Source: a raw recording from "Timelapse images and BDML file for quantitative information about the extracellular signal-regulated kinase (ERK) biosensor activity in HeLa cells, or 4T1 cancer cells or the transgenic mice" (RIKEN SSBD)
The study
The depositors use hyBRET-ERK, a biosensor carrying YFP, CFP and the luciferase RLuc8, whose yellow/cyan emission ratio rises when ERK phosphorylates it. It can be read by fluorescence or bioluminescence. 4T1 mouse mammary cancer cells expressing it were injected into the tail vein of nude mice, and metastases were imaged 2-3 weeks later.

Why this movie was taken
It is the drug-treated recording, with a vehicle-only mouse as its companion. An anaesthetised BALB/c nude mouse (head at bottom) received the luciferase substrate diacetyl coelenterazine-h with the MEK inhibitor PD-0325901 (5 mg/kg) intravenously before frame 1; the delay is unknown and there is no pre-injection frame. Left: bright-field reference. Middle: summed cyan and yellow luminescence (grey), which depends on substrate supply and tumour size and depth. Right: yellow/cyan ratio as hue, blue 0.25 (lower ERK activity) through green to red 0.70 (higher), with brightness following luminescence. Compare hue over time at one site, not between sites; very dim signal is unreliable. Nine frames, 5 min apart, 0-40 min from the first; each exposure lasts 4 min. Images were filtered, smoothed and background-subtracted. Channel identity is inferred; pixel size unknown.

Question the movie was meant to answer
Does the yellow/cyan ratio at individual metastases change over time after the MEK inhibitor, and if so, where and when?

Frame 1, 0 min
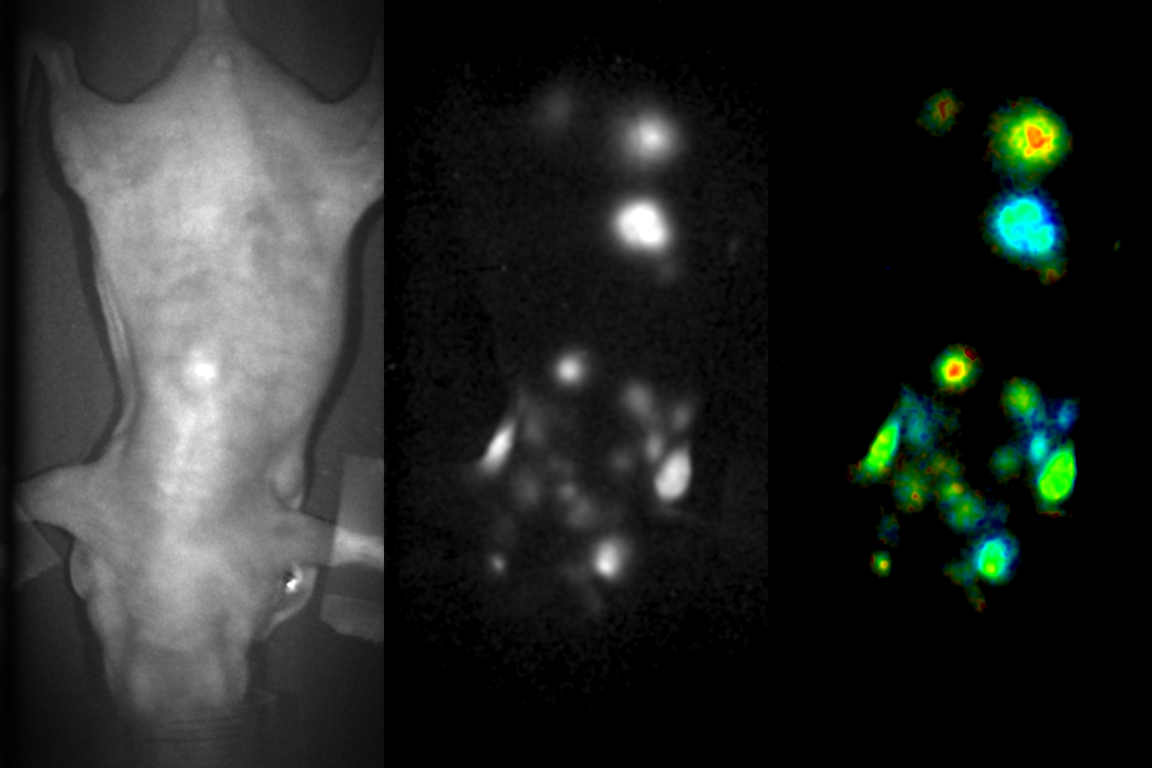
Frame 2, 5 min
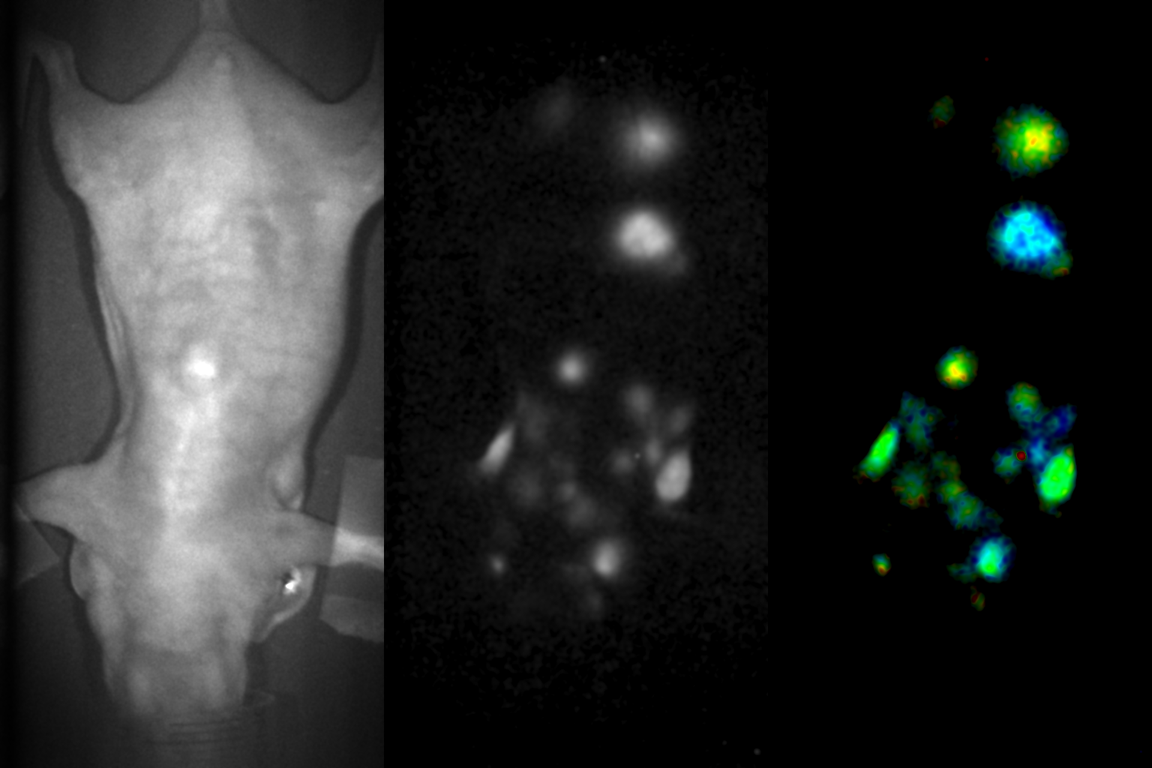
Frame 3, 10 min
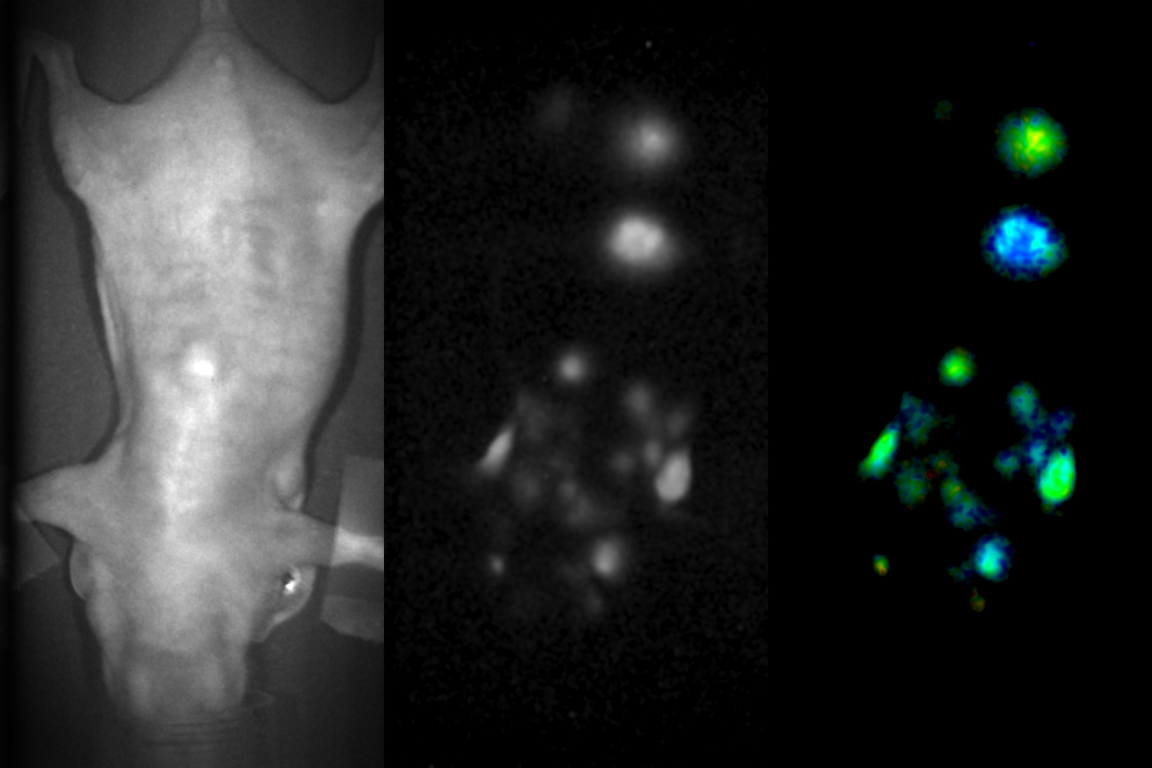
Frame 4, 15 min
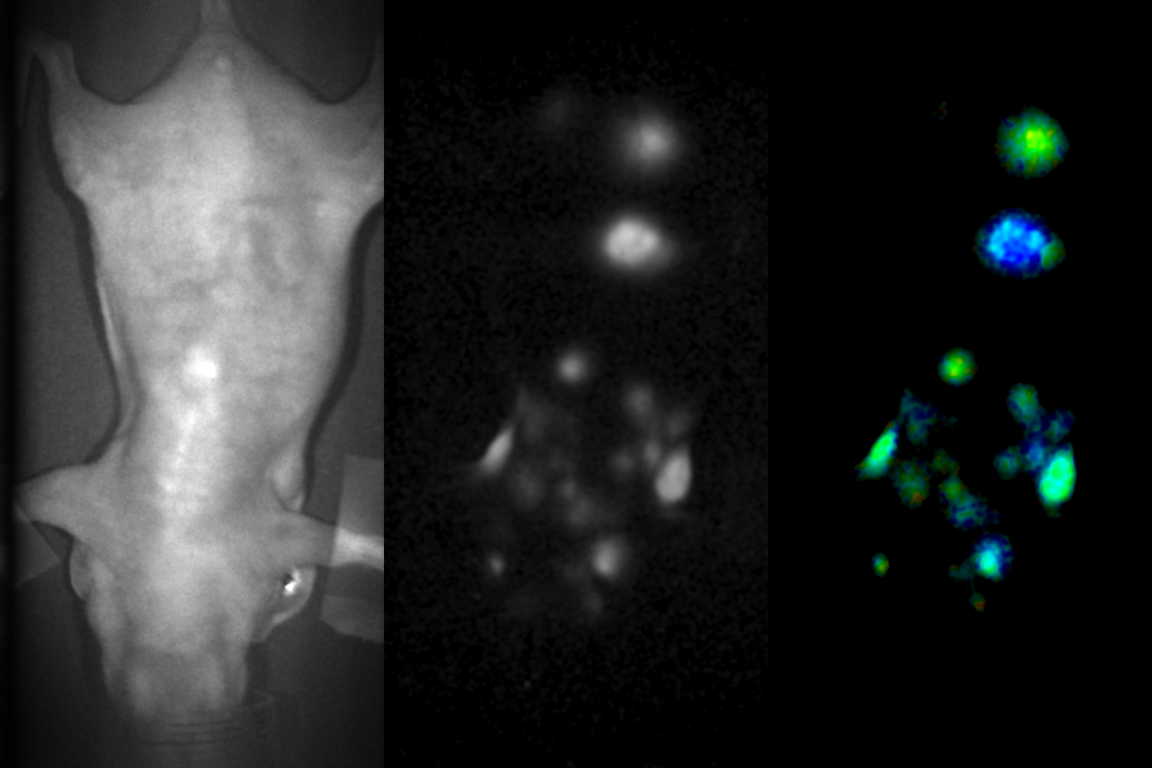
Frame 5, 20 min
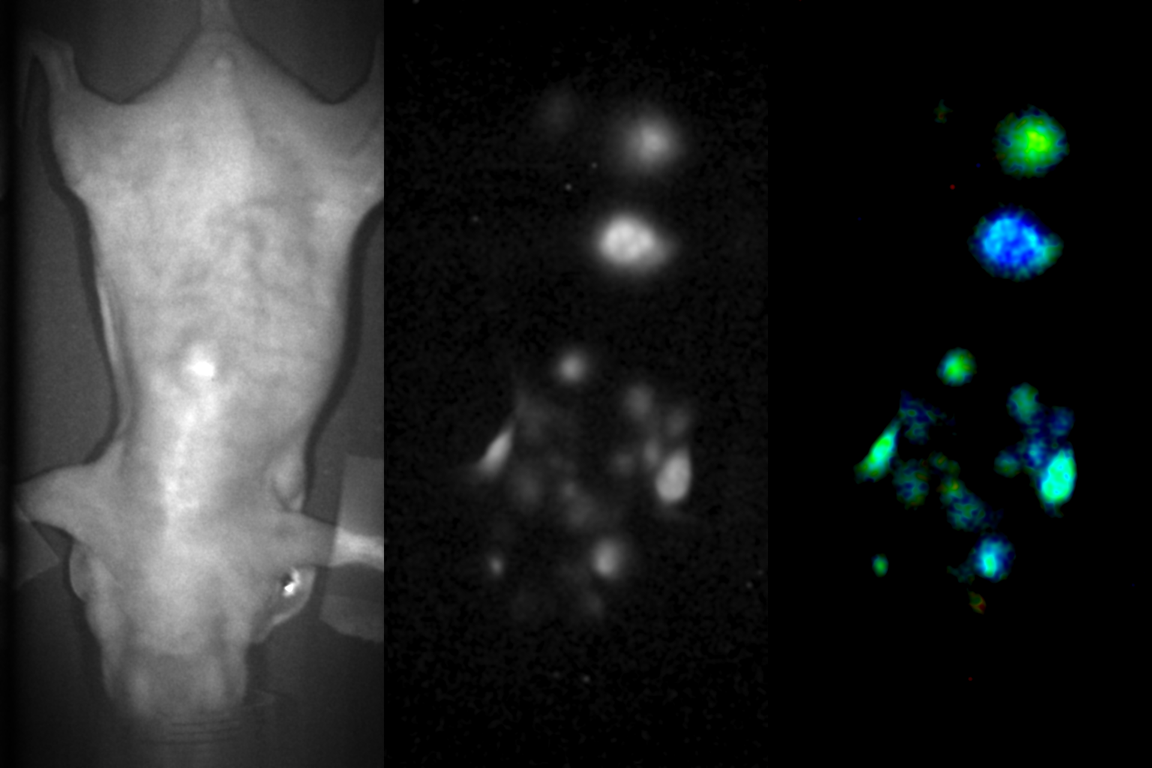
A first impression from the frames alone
Colonies lose sensor phosphorylation at different speeds after one systemic MEK inhibitor dose. Seen: the mid-trunk and most tailward colonies start with similarly high-ratio cores. The mid-trunk core reaches about its final level by 10 min. The tailward core is still visibly raised at 10-15 min and eases down until about 25 min, and the flank colonies also keep drifting to about 20-25 min. Established: MEK block lets phosphatases strip ERK and then the sensor, with drug delivery coming first. Inference: a fixed optical offset could explain different levels but not easily different time courses, so perfusion, drug entry or phosphatase activity may differ by site. Noise is a real limit with one sample every 5 min, and light mixed from core and rim could mimic a slow tail.

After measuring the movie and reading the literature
Tumours respond together; speed differences unproven
After one dose of a MEK-blocking drug, the sensor signal falls at all 12 tumour sites measured in one mouse, but the faster and slower falls that were picked out among the bright sites are too close to measurement noise to call real, and one dim site that does look slower could be drift.

First, what is missing or adverse. The deciding tests (a repeat in other animals, raw photon counts, a pre-injection baseline, drug, perfusion or phospho-ERK measurements) cannot be run here. And when all 12 measurable sites are tested together with random noise only, a single shared rate is rejected (p=0.003-0.041), because one dim chest site, not one the first reader named, falls almost linearly; without it, a post-hoc step, the other 11 fit.

MEK block should let phosphatases strip ERK and then its sensor, lowering the yellow/cyan ratio. That fall is seen at 12 of 12 sites, by 8-31%; five bright colonies fall 22-31%, close to the published 25% in 35 min. Vehicle control sites are mixed: three bright ones change by under 6%, four others drift by 13-22%.

The claimed difference is between mid-trunk and tailward. At 10 min the small tailward core holds 50% of its fall and mid-trunk 22%, so the eye had something to see. By 15 min both hold 21%, and mid-trunk settles at about 20 min, not 10. In wider regions all five half-times are 6.5-7.9 min, close together for 4-min exposures every 5 min. The pair alone gives p=0.03-0.25, tailward always slower; as the widest of ten pairs it gives p=0.26-0.35. Its 10-min gap gives p=0.010-0.038, or 0.042-0.195 for any time point. The flanks do ease down until about 20-25 min, but so do others.

A null here is not equality: a true twofold difference would be found 72% of the time, a 1.5-fold one 29%. Conversely, slow drift can create a difference. The same 11-min decay multiplied by each of 11 vehicle curves fits as 9 to 83 min, so the dim slow site is not secure evidence either.

Processing could contribute: filtering, smoothing, per-frame background subtraction and shrinking mix core with rim, the view projects colonies at different depths, and 4-min exposures blur the early fall. ROI size changes the gap, as mixing would predict.

My reading for the five bright colonies is a shared course too coarsely sampled to rank (about 65%); a real site difference remains possible (about 15%), cause untested. The nearest opened paper is the source, PMC5997707, whose legend says each tumour is plotted over time and whose discussion cautions against comparing tumours (figure not viewable). PMC6037736 shows unequal drug engagement between metastases. Only a ranking of speeds would be new, and it is not established.

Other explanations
A. Optical mixing, organ movement or core/rim composition makes the tailward colony look slower (about 15-20%, including local drift at c490). For: tailward centroid drifts about 4 px; gap shrinks with ROI size; c490 is dim and in the crowded chest. Against: tracking does not remove the core gap, and c490 stays slow with tracking at three radii.

B. Real site difference in drug arrival, entry or dephosphorylation (about 15%). For: consistent tail/mid order; the 12-site rejection. Against: no support among the five bright sites; c490 was not the colony claimed; vehicle-size drift can mimic it. No perfusion, drug or phospho-ERK measure, no replicate, unknown delay before frame 1.

C. Luminescence-dependent ratio error rather than ERK (under 5% for the whole fall; possible contributor to shape). For: brightness roughly halves between frames 1 and 2 at many drug-movie sites; vehicle t175 fades and its ratio falls 22%. Against: vehicle c464 nearly halves (0.49 to 0.27) while ratio goes 0.418 to 0.436, though it later falls 15%; drug ratios keep falling after brightness levels off; the paper reports no drug effect with the phosphosite-mutant sensor.

D. Fixed optical offset: changes level, not normalised course; not needed if courses are equal.

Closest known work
Nearest: PMC5997707 (opened in passages): same sensor, drug, cells and per-tumour time plot. Left as new would be only a ranking of tumour speeds, which these data do not establish.

PMC10141594 (opened in passages): bioluminescent ERK indicator with the same drug (mirdametinib) in tumours and brain; peak at 2 h, brain kinetics not discernibly different. Intensity sensor, hours scale, not many metastases in one mouse.

PMC6037736 (opened in passages): doxorubicin-chromatin binding differs between and within metastases of one mouse; different drug and readout, no minute-scale ERK kinetics.

PMC6019737 (abstract only): hypoxic pancreatic tumour regions resist PI3K-pathway drugs; resistance, not speed.

PMC6209006 (abstract only): uneven trastuzumab access in xenografts and metastases; antibody distribution.

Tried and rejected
- My first draft excluded dim sites as too loosely fitted and tested only five. Testing all 12 rejects a shared rate through c490; now reported first among the adverse results. Removing c490 is post hoc.
- Fixed ROIs: the tailward colony drifts about 4 px, so tracked ROIs were added.
- Colony just headward of the tailward one: centroid moves over 10 px and its trace is non-monotonic; left out of the five, included in the 12.
- Hue clipping: at most 0.3% of pixels at red, up to 5.8% at blue in late frames; the five cores lie between 0.347 and 0.651.
- Display saturation: 545 grey pixels, frame 1 only; affects weights, since ratio comes from hue.
- Vehicle frame 9 too dim, excluded.
- Not runnable: raw photon counts, pre-injection baseline, perfusion or drug measurement, repeat doses or animals.

